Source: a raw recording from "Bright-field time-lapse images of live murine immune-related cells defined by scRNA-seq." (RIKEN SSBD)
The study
The depositors filmed single live mouse cells, then isolated each with an automated cell picker and assigned its type by single-cell RNA sequencing. One set covers three cell lines (T cell, leukemia, hematopoietic progenitor), apparently imaged as a mixture (inferred from the file name); another covers primary blood mononuclear cells.

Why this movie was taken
It is one of many recordings in a collection pairing live-cell images with a sequencing-defined type, and was not chosen for any event. This cell was assigned to the hematopoietic progenitor line. Greyscale bright field, Nikon Ti2-E inverted microscope, 20x objective, one focal plane; there is no fluorescent marker, and brightness is optical contrast that depends on focus. 30 frames, 1 min apart, 0 to 29 min. The field is a 32 x 32 µm crop, enlarged 4x to 0.08 µm per pixel, with one fixed contrast; fine detail is limited by the original 0.32 µm pixels. The crop appears re-centred on the cell in each frame (inferred), so travel cannot be measured. No treatment is recorded; medium, temperature and substrate are unknown.

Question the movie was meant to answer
No specific question is stated. What do the cell's outline, size and internal texture look like over 29 min, and do they change?

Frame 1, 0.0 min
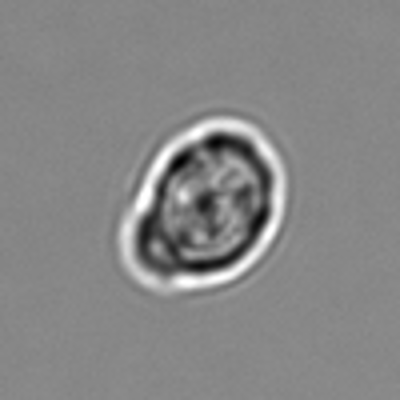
This is a single mouse cell from a hematopoietic progenitor line, the kind of cell that stays immature and keeps dividing while retaining some capacity to form blood lineages. In progenitors generally, a large nucleus fills much of the cell, leaving a thin layer of cytoplasm with mitochondria and other organelles. An actomyosin cortex beneath the membrane holds these non-spread cells round, and local changes in its tension or its attachment to the membrane let them push out blebs or lobes. With no label and no recorded treatment, the movie tests how stable this shape and interior are over half an hour of unperturbed behaviour.

The cell starts out intact but polarised: a compact, slightly oval body about 10 µm across carries one broad, blunt lobe, set off by shallow notches and a dark boundary across its base. The lobe is probably cytoplasm pushed out as a bleb, or a uropod-like rear or blunt leading protrusion; a small attached neighbour or fragment is also possible, and one frame cannot decide. The continuous, sharply refracting edge suggests that the membrane is whole. The mottled body probably combines nucleus and overlying organelles; the dark central spot could be a nucleolus, but focus alone could produce it. Nothing indicates mitosis.

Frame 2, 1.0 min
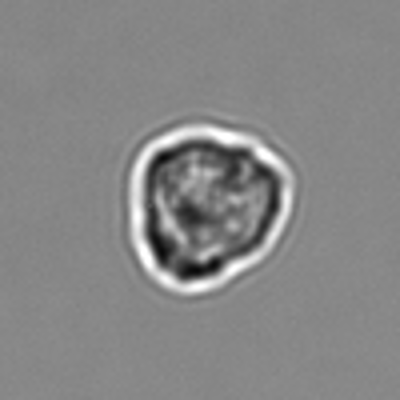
The progenitor has remodelled its surface within a minute: the pinched-off lobe and the dark boundary across its base are gone, and the cell has shortened into a blunt, roughly triangular body. One broad end still tapers near the lobe's former position, while a low bulge bordered by a shallow dent now shows on the opposite upper flank. Most simply, the cortex drew the lobe back and its cytoplasm rejoined the body as tension was redistributed. In other cells, blebs commonly retract through contraction of a newly formed cortex over 1-2 min [PMC4632591], which fits this pace. Rolling of this rounded cell could also hide a lobe, and one-minute sampling cannot exclude it.

The loss of the boundary favours a protrusion of the cell itself over the attached neighbour or fragment considered earlier. The interior pattern has also rearranged, with the darkest patch now off-centre, so its identity as a nucleolus remains unsupported. The continuous edge gives no sign of rupture.

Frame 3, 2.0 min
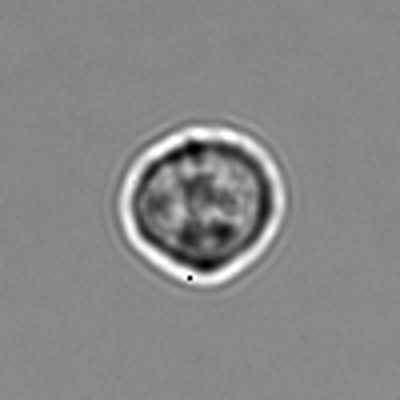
The progenitor keeps rounding up: the bulge and dent on its upper flank have smoothed out, and the broad lower end has narrowed to a shallow corner on an otherwise nearly circular outline. The thick dark cap beneath that end, set off by bright curved lines a minute ago, has shrunk to a small patch, as expected if peripheral cytoplasm flowed back into the body. Cortical tension has probably become more even around the cell, pulling in the remnants of the earlier protrusions. Overall size is similar, so this looks like redistribution rather than swelling or shrinkage, although one focal plane cannot give volume.

Several coarse dark patches now replace the finer mottling inside. Organelles or the nucleus may have shifted, but rolling or a focus change would do the same, so they cannot be read as condensed chromosomes or nuclear fragments. The black dot in the rim is most likely a saturated-pixel artefact, not a granule or membrane break.

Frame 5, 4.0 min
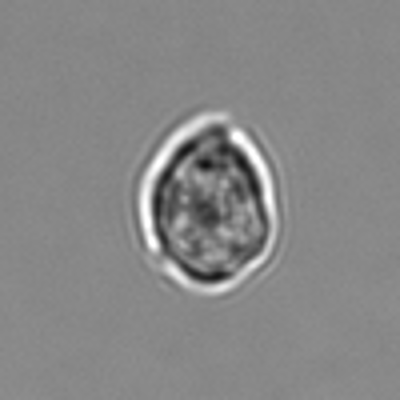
The progenitor breaks its symmetry again, so the rounding at 2 min was a pause rather than a settled state. It first pushes a blunt, dark-filled shoulder out beside a shallow dent, then within the next minute loses that shape and lengthens into an egg about 14 µm by 10.5 µm, tapering to a narrow nose. Because the cell narrows as it lengthens and its projected area stays within about 4%, this looks like redistributed cytoplasm rather than growth. Uneven cortical contraction, squeezing the flanks while the cortex yields at one end, is the likely driver. A motile front or uropod-like rear is possible, but re-centring hides any travel, and tilting of an already elongated cell could contribute.

The refractive rim is interrupted beside the nose and on the opposite lower flank, probably where the edge is thin, sloping or out of focus. The body keeps its contrast and size, which argues against rupture. The interior is finely mottled again, so the coarse patches were not lasting structures in this view.

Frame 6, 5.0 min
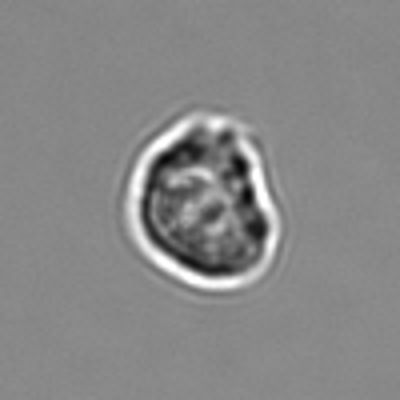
The progenitor keeps its tapered end but gives up the symmetric egg shape: the nose blunts, one flank flattens into a shallow hollow above a low shoulder, and the opposite flank bows outward. Length barely changes and the cell is only slightly wider, so cytoplasm has probably shifted sideways under uneven cortical tension rather than the cell having grown.

The interior now looks sorted into zones. Dark patches gather beneath the nose and along the hollowed flank, while a finely mottled, rounded domain fills the fuller side, edged by a bright arc facing the nose. This domain could be the nucleus, displaced away from organelle-rich cytoplasm, and the dark spot near its middle could be a nucleolus, as one lay near the cell centre a minute ago. A membrane fold, cell rotation or a focus shift could give the same pattern.

The rim gap on the lower flank has closed, supporting an optical cause over membrane damage; the edge beside the nose remains faint.

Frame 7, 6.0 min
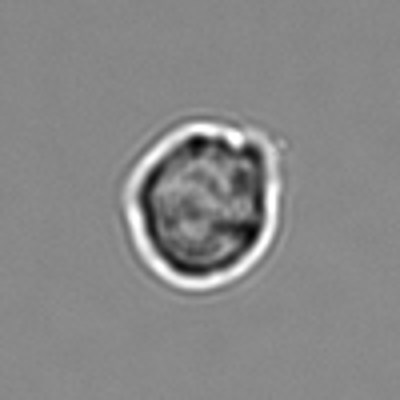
The progenitor gives up its nose and rounds again, while the flank beside the nose, hollow a minute ago, pushes out into a low bulge. The cell becomes slightly shorter without an obvious change in area, so cytoplasm has probably flowed from the retracting nose into the bulge. A sharp notch with a bright bead separates the two, as if the cortex still pinches there while its neighbour yields. The bulge's smooth, fainter edge would suit a shallow bleb, but a broad cortical relaxation or cell rotation would also fit.

The dark patches under the nose and hollow flank have mostly thinned to a peripheral band, leaving a wedge that runs inward from the former shoulder, perhaps a surface fold or crowded organelles. The bright arc has gone and mottling fills most of the cell, weakening my reading of that arc as a nuclear boundary. The tiny speck beyond the bulge could be a thin protrusion tip, a shed vesicle or debris. The outline remains otherwise continuous, with no sign of rupture.

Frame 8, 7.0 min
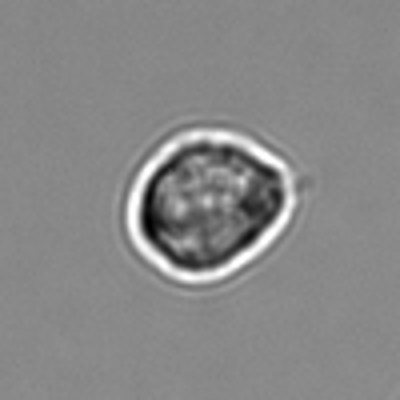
The progenitor turns the low bulge into its new tapered end: the notch and bright bead that set the bulge apart have gone, and two nearly straight flanks now converge on one blunt corner. The bulge and the tiny speck beyond it have both moved about 25-30° round the body in the same sense, so the cell has probably turned a little as well as changed shape. It is also slightly more elongated, with little change in projected area. Cytoplasm may have moved into the bulge as the pinched cortex relaxed, and such smooth incorporation would favour broad cortical yielding over an isolated bleb, but the turn could also have hidden the notch.

The speck now shows as a faint dark smudge just off this end. Its shared movement makes a thin protrusion tip or tethered vesicle more likely than passing debris, but no connection is resolved.

The inward wedge has gone, and a dark patch lies behind the blunt end while coarser granularity fills the body. Crowded organelles could enter the taper this way, but a focus shift could also reshape the texture. The closed rim suggests an intact cell.

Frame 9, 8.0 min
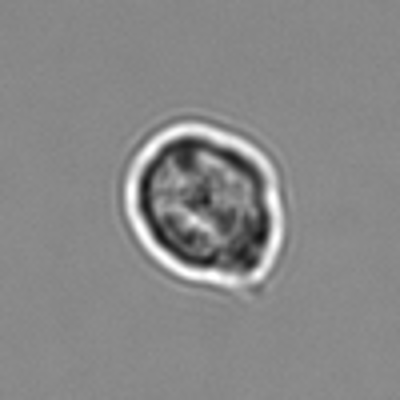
The progenitor has probably turned as a whole. Its tapered end has swung about 70° around the body, and the small speck has moved through the same angle, so it still sits just off the tip. Dark cytoplasm is also still packed behind that end. One pole keeping its shape, contents and speck fits rotation better than a new protrusion forming as the old one retracts. The smaller turn a minute ago went the same way, so turning may explain part of the earlier shape changes that I credited to cytoplasmic flow.

The shared movement strengthens the case for a tethered vesicle or thin protrusion tip. The pole may be a uropod-like rear, but travel is hidden.

The cell also deforms: shallow hollows now flank the taper and another dents the far shoulder, suggesting uneven cortical tension. A faint curved border again separates the mottled body from the dark pole, reviving the possibility of a large nucleus beside crowded organelles. The central dark spot could be a nucleolus, though focus could produce both features.

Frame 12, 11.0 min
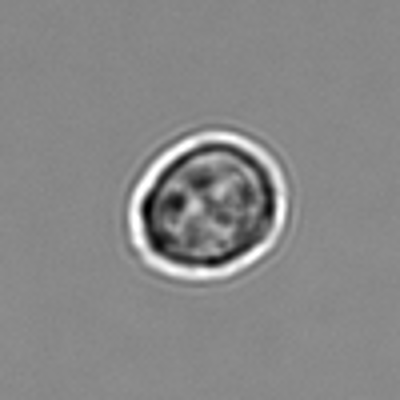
The progenitor rounds up again after drawing its pole out to a point. By 9 min the blunt taper had broadened and several flanks had flattened, making the cell angular. By 10 min it was a teardrop about 13 µm long, with dark cytoplasm behind a sharp, faint tip. A minute later the point is gone and the cell is a short oval, about 12 by 10.5 µm, with only a shallow dent on one flank. Its projected area has fallen by about 8% since 9 min, as expected if the cell became rounder and taller rather than lost volume.

Cortical contraction probably pulled the tip in, returning its cytoplasm to the body. Alternatively, the cell tipped so that its pole now points along the viewing axis. Coarse dark patches also appeared when it rounded at 2 min, which would suit an end-on view, but focus could produce them too.

The speck is no longer distinct from 9 min on. It may have been a thin tip later drawn into the point, so a tethered vesicle is less secure than I suggested. The rim is continuous, and nothing suggests rupture or division.

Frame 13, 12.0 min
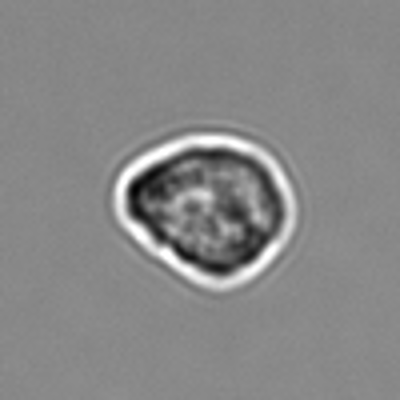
The progenitor breaks its roundness again, and does so in two places. One flank pushes out into a broad, blunt end, a second shallow corner forms on the underside, and a nearly straight edge spans the gap between them. The cell reaches about 14 µm long, and its projected area rises by about 14% in one minute. Growth that fast is implausible, so the cell has more likely flattened or tipped back onto its side, reversing the compact view of a minute ago. Cytoplasm has probably also been pressed into regions where the cortex yields, and one plane cannot separate these causes. A small notch with a bright bead on the straight edge could mark a local pinch or fold, like the one at 6 min.

The coarse patches have broken up into finer mottling, as they did after the rounding at 2 min. This repeat suggests they depend on how the rounded cell is oriented or focused, rather than being lasting structures. Dark cytoplasm again lines the blunt end, and a small dark spot half-ringed by a bright arc could be a nucleolus, but is unproven. The closed rim suggests an intact membrane.

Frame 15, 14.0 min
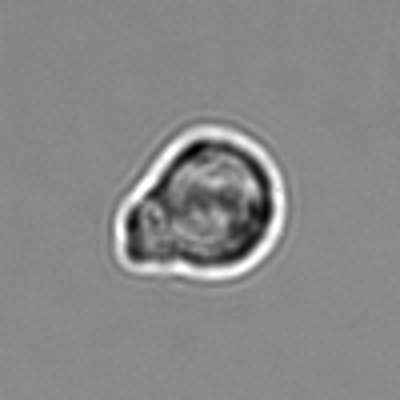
The progenitor gathers itself into a round body with one blunt, squared lobe, much like the form it had at 0 min. It got there in two steps: by 13 min the pinch on its straight edge had smoothed out and dark material sat at opposite ends of an angular cell. Within the next minute the body rounded and a lobe about 3-4 µm long stood out, with shallow notches on both sides of its base. A contracting cortical band at this neck, with a yielding cortex beyond it, could squeeze cytoplasm into the lobe, although rotation might have brought it into view.

The lobe's return strengthens the case that the first one belonged to this cell. Its grainy interior and small ring, perhaps a vesicle or fold, suit an organelle-containing, uropod-like lobe better than a fresh bleb, which is typically clear. The body now holds a rounded domain about 7-8 µm across, probably the nucleus, too large to enter the neck; focus could sharpen its edge. The lobe's small size and lack of recognisable chromosomes give no support for division.

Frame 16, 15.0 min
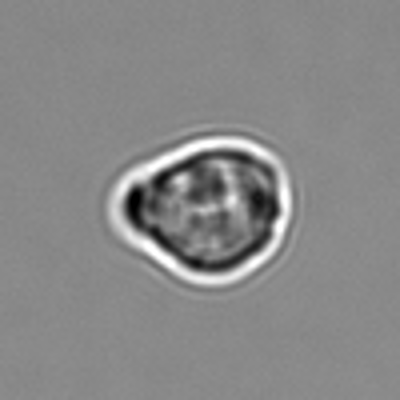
The progenitor draws most of its squared lobe back into the body, leaving a short, blunt nose. The cell is now lemon-shaped: the notches that marked the neck have opened into nearly straight or gently hollowed flanks, while length stays about 14-15 µm and projected area changes little. The constricting cortex has probably relaxed, letting lobe cytoplasm rejoin the body. A modest turn, about 25° judged by the pole's shift, could contribute by presenting the lobe from another side.

The pole stays on the same side of the body, which suits a uropod-like end that changes shape better than unrelated blebs, although travel remains hidden. Dark material caps the nose, but its steep curvature could darken it optically.

The opposite end has become angular, with a small dent and dark contents, perhaps a new local cortical pinch. The rounded domain and small ring are no longer distinct, so my nuclear reading at 14 min, including its being too large for the neck, is less secure. The unbroken rim still suggests an intact cell.

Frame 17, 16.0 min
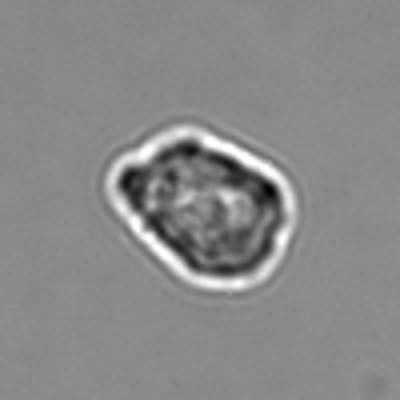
The progenitor keeps its nose but lets the neighbouring flank yield, trading the lemon shape for an angular, four-cornered body. A new shoulder bulges beside the nose across a shallow notch, while the flanks on either side of the body flatten into long, nearly straight edges. The cell lengthens by about 1 µm, to nearly 15 µm, and its projected area rises by about 9%. Uneven cortical tension has probably moved cytoplasm between corners while the cell spread or flattened a little, because real growth would not be this fast.

The nose and the dent at the opposite end have both shifted about 10-20° in the same direction, suggesting a modest whole-cell turn. The dark patch near that dent moved the other way, so rotation alone does not explain the change. The surviving nose fits a persistent pole, although its uropod-like identity remains unproven.

Dark material lines three corners, where crowded organelles or edge curvature could produce it. A bright line inside the far edge might be a nuclear border or membrane fold. The rim remains continuous, with no sign of rupture.

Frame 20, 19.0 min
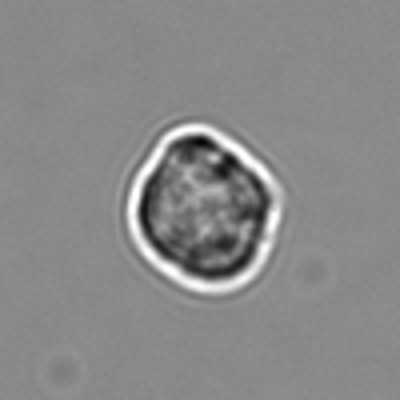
The progenitor gathers itself over two minutes, then pushes out a new blunt lobe while it appears to travel. By 17 min the shoulder beside the nose sharpens into a small peak and the nose side fills with coarse granules, while a smoother, bright-edged domain occupies the opposite end; this sorting fits a nucleus beside organelle-rich cytoplasm. By 18 min the corners have merged into a slanted oval with small bright-beaded notches near both ends, probably as cortical tension evened out. Now the cell is rounder still, apart from a lobe above one hollowed flank and a small, faint corner nearby. The smooth domain is again indistinct, so rotation or focus may contribute.

I said travel was hidden, but faint out-of-focus background spots offer a reference. One shifts by about 6, then 1.5, then 3 µm relative to the cell over successive minutes from 16 min, always the same way. A second keeps its spacing of about 21.5 µm from the first, as marks fixed to one surface would. The cell is therefore probably moving, roughly away from the nose and lobe. That would suit a trailing, uropod-like end, but passive drift of a loose cell remains possible.

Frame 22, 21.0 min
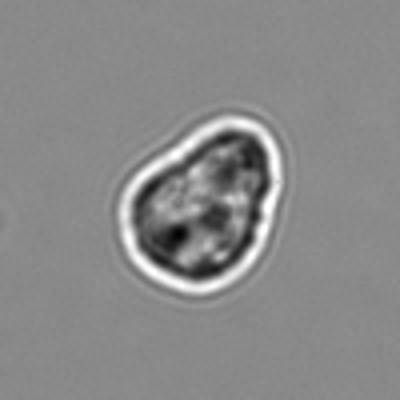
The progenitor reshapes its small lobe into a broad pole, lengthening from a near-round cell to a pear about 14 µm long. By 20 min the lobe has merged with the hollowed flank into a blunt taper whose tip edge is faint and patchy. By 21 min the pole is fuller and evenly rimmed, so the faint tip was probably thin or out of focus rather than ruptured. The pole swings roughly 25-35° and a small notch beside it moves the same way, suggesting a partial whole-cell turn, while one flank hollows as the cortex probably tightens there and presses cytoplasm into the pole.

The background shift peaks here. One spot moves about 9.5 µm relative to the cell in the first minute and about 4 µm in the next, in much the same direction as before, if it is the same spot. If it is fixed, the cell covered most of a cell length in a minute, roughly pole-last, as a uropod-like rear would travel, though passive drift remains possible.

Two coarse dark patches now sit in the wider end of a clearly elongated cell, so my earlier link between such patches and a rounded, end-on view looks too simple.

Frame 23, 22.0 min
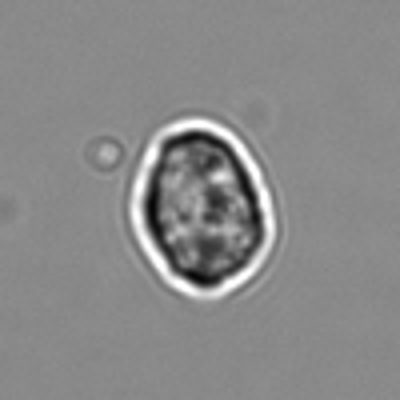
The progenitor gives up its pear shape for a more even oval, about 13.5-14 µm by 10.5 µm, with projected area only about 6% smaller. The notch beside the pole has smoothed out and the hollow flank now bows outward, so cortical tension there has probably relaxed and let cytoplasm spread back along the cell. The narrower end has also swung by about 30-50°, the opposite way to the last turn. Whole-cell rotation could explain this, but so could retraction of the old pole and growth of a new one. The other end now tapers to a low, dark-lined corner, making the trailing-pole reading less clear.

Travel slows as the pole relaxes: a background spot shifts only about 1 µm in this minute. Two spots are in view again with the spacing they had at 19 min, which supports reading them as fixed marks.

The two coarse dark patches are replaced by smaller ones spread through the cell, so they were not fixed structures in this view.

A round, vesicle-like particle about 2-3 µm wide now lies beside the cell. It could be shed material, but drifting debris is as likely, because no release or tether is seen. The rim stays closed.

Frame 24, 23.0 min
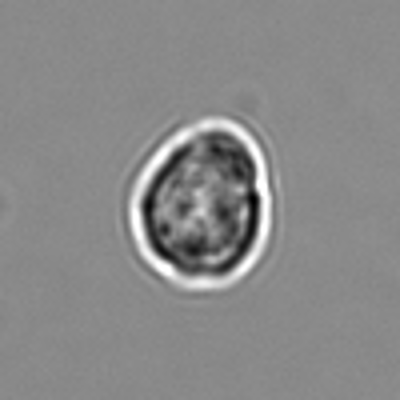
The progenitor pulls in the corner it had just formed and becomes polarised toward the other end. The corner flattens into a broad base with a faint central dent, while the opposite end leans to one side as one flank straightens and the other curves. Length falls only slightly, to about 13 µm, with width nearly unchanged, so uneven cortical contraction has probably shifted cytoplasm without a clear change in size.

A small notch with a bright bead now indents one flank beside the narrower end, where dark granules gather. As at 6 and 12 min, this could be a local cortical pinch or fold, here partly setting off an organelle-rich pole. A bright arc inside the broad end might edge the nucleus, but focus or rotation could produce it.

The vesicle-like particle has gone from view. Two faint background spots shift only about 1 µm, so the particle was probably loose rather than fixed beside the cell, favouring drifting material over a tether, although it may have left focus. If the spots are fixed, the cell is also nearly stationary while it remodels, so its shape changes do not require travel. The closed rim suggests an intact cell.

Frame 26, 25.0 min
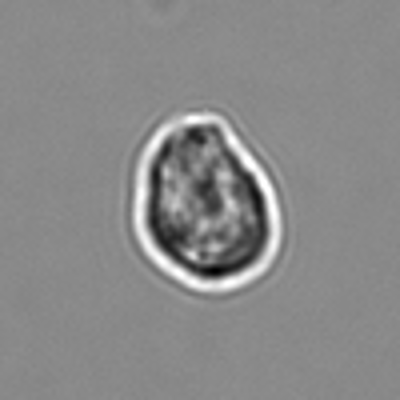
The progenitor builds on its existing pole rather than choosing a new one, and spreads as it does so. By 24 min the narrower end has become a broad conical lobe, set off by a sharp notch on one flank and a shallower dent on the other. The cell lengthens from about 13 to 14 µm and widens to about 12 µm, so its projected area rises by about 15%, which points to flattening or tipping rather than growth. A tightening cortical band at the shoulder could press cytoplasm into the lobe. By 25 min the sharper notch has filled in and that flank has smoothed, but the other remains straight to slightly hollow, leaving a narrower, lopsided pear whose area has fallen about halfway back. Tension has probably relaxed on one side only, although a modest turn could add to the asymmetry.

The opposite end's dent disappears and its base becomes a shallow, dark-lined corner. The bright arc there is lost, so it gives little support for a nuclear edge. Dark material returns to the pole tip only at 25 min, so organelle crowding there is intermittent or depends on focus.

A background spot shifts about 10 µm up to 24 min, if it is the same one, then less than 1 µm. If it is fixed, the cell made one quick step, roughly pole-last, as it spread, then reshaped almost in place.

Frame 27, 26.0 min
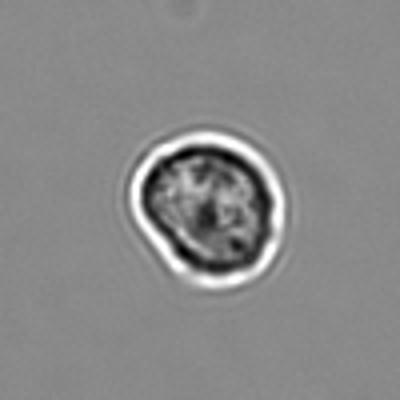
The progenitor abandons the pole it had been building and gathers into a compact, slanted oval, shortening from about 13.5 µm to 12.5 µm while its outline becomes rounder. Cortical contraction has probably drawn the pole's cytoplasm back into the body. The dark band inside the rim is now thicker and more even, as steeper sides of a rounder, taller cell could produce, so a projected area about 9% smaller need not mean lost volume; tipping or a focus change would also fit.

The cell is not evenly round: one flank has straightened, and shallow dents on either side set off a low, blunt swelling roughly opposite the lost pole. This could be an early lobe squeezed out between stiffer cortical regions, though a large turn could have carried the old pole there. A compact dark granule sits in it, and a central dark patch persists, a possible nucleolus but still unproven.

A background spot shifts by about 1.5-2 µm; if it is fixed, the cell is moving again, although drift remains possible. The closed rim suggests an intact cell.

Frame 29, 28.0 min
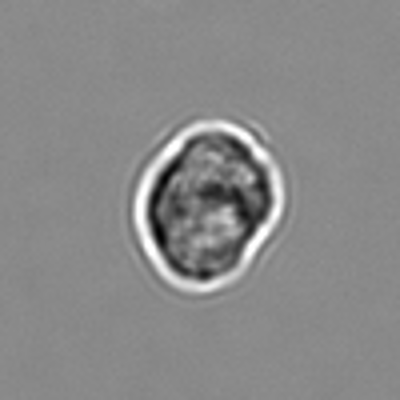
The progenitor leaves its compact form and stretches again, now yielding at two opposite ends. By 27 min it is angular, with a flat edge between two sharp corners, as if the cortex were taut there, while the low swelling on the opposite side has a fainter, softer rim. By 28 min the flat edge has domed outward between shallow dents, and the swelling side has become a blunt end beside one hollowed flank. The cell lengthens modestly, from about 12.5 to 13 µm, with little change in width, so cytoplasm has probably been squeezed toward both ends, although a tall, rounded cell tipping over would also lengthen and thin the dark band inside its rim, as seen.

The central dark patch is now a curved band reaching toward the hollowed flank. A membrane fold or crowded organelles could explain it, weakening the nucleolus reading. It does not resemble a clear metaphase plate, and the opposite flank bows outward, so division is unsupported. The fully closed rim suggests an intact cell.

Up to 27 min a background spot shifts back by nearly 2 µm, undoing the previous minute's shift, so the cell makes little net progress before the spot leaves view.

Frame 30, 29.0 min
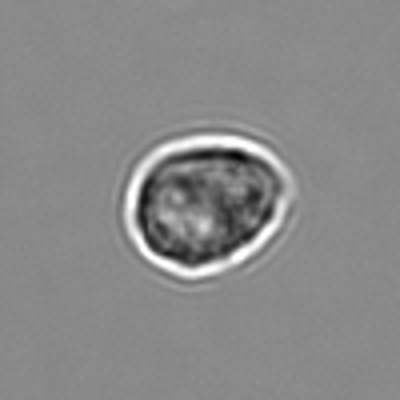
The progenitor ends the recording by swinging its long axis through about 50-65° without clearly changing size (about 13 by 10.5 µm). The domed end withdraws, the shoulder above the hollowed flank tapers into a nose, and that flank nearly straightens while the other end shrinks to a shallow corner. Cortical contraction has probably pressed cytoplasm from the dome into a yielding shoulder. A whole-cell turn is also possible, since the darkest inner rim moves round to a neighbouring flank, but the flank and corner staying almost in place favour local remodelling.

The edge fades at the nose tip, as at 4 and 20 min, so it is probably thin or sloping rather than torn. The curved dark band has broken into scattered patches, so it was not a lasting structure in this view.

Over 29 min the cell repeatedly forms and loses poles while its approximate size and contrast persist. This suggests an intact cell with an active cortex; division is not seen, and nucleus, organelles and uropod-like rear remain unidentified.

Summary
A rounded hematopoietic progenitor keeps its shape through the balance between its contractile actomyosin cortex and the cytoplasm the cortex encloses. When tension becomes uneven, cytoplasm is probably squeezed toward yielding regions; when tension evens out, the cell rounds again. This mechanism is inferred, since nothing is labelled.

The cell began with a pinched lobe (0 min), lost it by 1 min and was nearly round at 2 min. It became egg-shaped at 4 min, and a flank bulge at 6 min became a tapered pole at 7 min. From 6 to 8 min, the pole and a nearby speck swung together, about 25-30° and then 70°, so whole-cell turning explains part of the change. The cell drew out to a point at 10 min, shortened at 11 min and formed a grainy lobe at 14 min, mostly withdrawn by 15 min. Further poles appeared at 19-21 and 24 min, with compact forms at 11 and 26 min. It ended with a new nose at 29 min. From 16 to 24 min it probably also travelled, in bursts. I saw no division or sustained rupture.

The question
The movie largely answers this. The outline clearly changes, usually within a minute or two, between lobed (0, 14 min), near-round or compact (2, 6, 11, 19, 26 min), pear-like or oval (21, 22 min) and tapered forms (10, 29 min). Size shows no lasting trend: length stays between about 12 and 15 µm, and projected area between 100 and 120 µm². Area can still change by about 15% in a minute, too fast for growth, so flattening or tipping is likely. Volume remains unknown because only one plane was imaged. The interior stays mottled, but its dark patches, rounded domain and arcs repeatedly vanish or rearrange, and focus and rotation prevent these changes being assigned to nucleus or organelles. Three other progenitor recordings in the collection also change outline within minutes, with area varying by about 4-9% around its mean against 5% here. One T-cell-line and one leukemia recording reshape too, so the behaviour is not special to progenitors.

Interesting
1. Background spots moved past the cell in one overall direction, about 25 µm from 16 to 23 min, in steps of 1-9.5 µm per minute, with a likely further 10 µm step by 24 min. Two spots kept a constant spacing of about 21.5 µm, as fixed marks would. During the larger steps the longer end lay roughly at the rear, within about 60°. This could be burst-like migration with a trailing, uropod-like pole. Confidence is moderate that the cell moved, but low that it drove itself, since flow could carry a loose cell. Track uncropped recordings against substrate-fixed beads and compare with dead cells.

2. The cell made a necked lobe at 0 and 14 min, and the later one looked grainy. Another progenitor recording shows grainy necked lobes forming and going repeatedly. This could be a recurring organelle-containing, uropod-like pole rather than a simple bleb; hematopoietic progenitors can polarise and gather uropod proteins when migrating [PMC2794375]. Recurrence is fairly secure; identity and continuity of the pole are uncertain. Label mitochondria, nucleus and a uropod marker such as CD44 or phosphorylated ERM, in 3D.

3. Bright-beaded notches sometimes came before a new or stronger pole, as at 6, 18 and 23 min, so local cortical contraction could direct cytoplasm there. My confidence is low. Dents also accompany poles that are already present or about to shrink (4, 14, 24 min), and turning contributed after 6 min. Image myosin and membrane reporters every few seconds, then inhibit myosin.

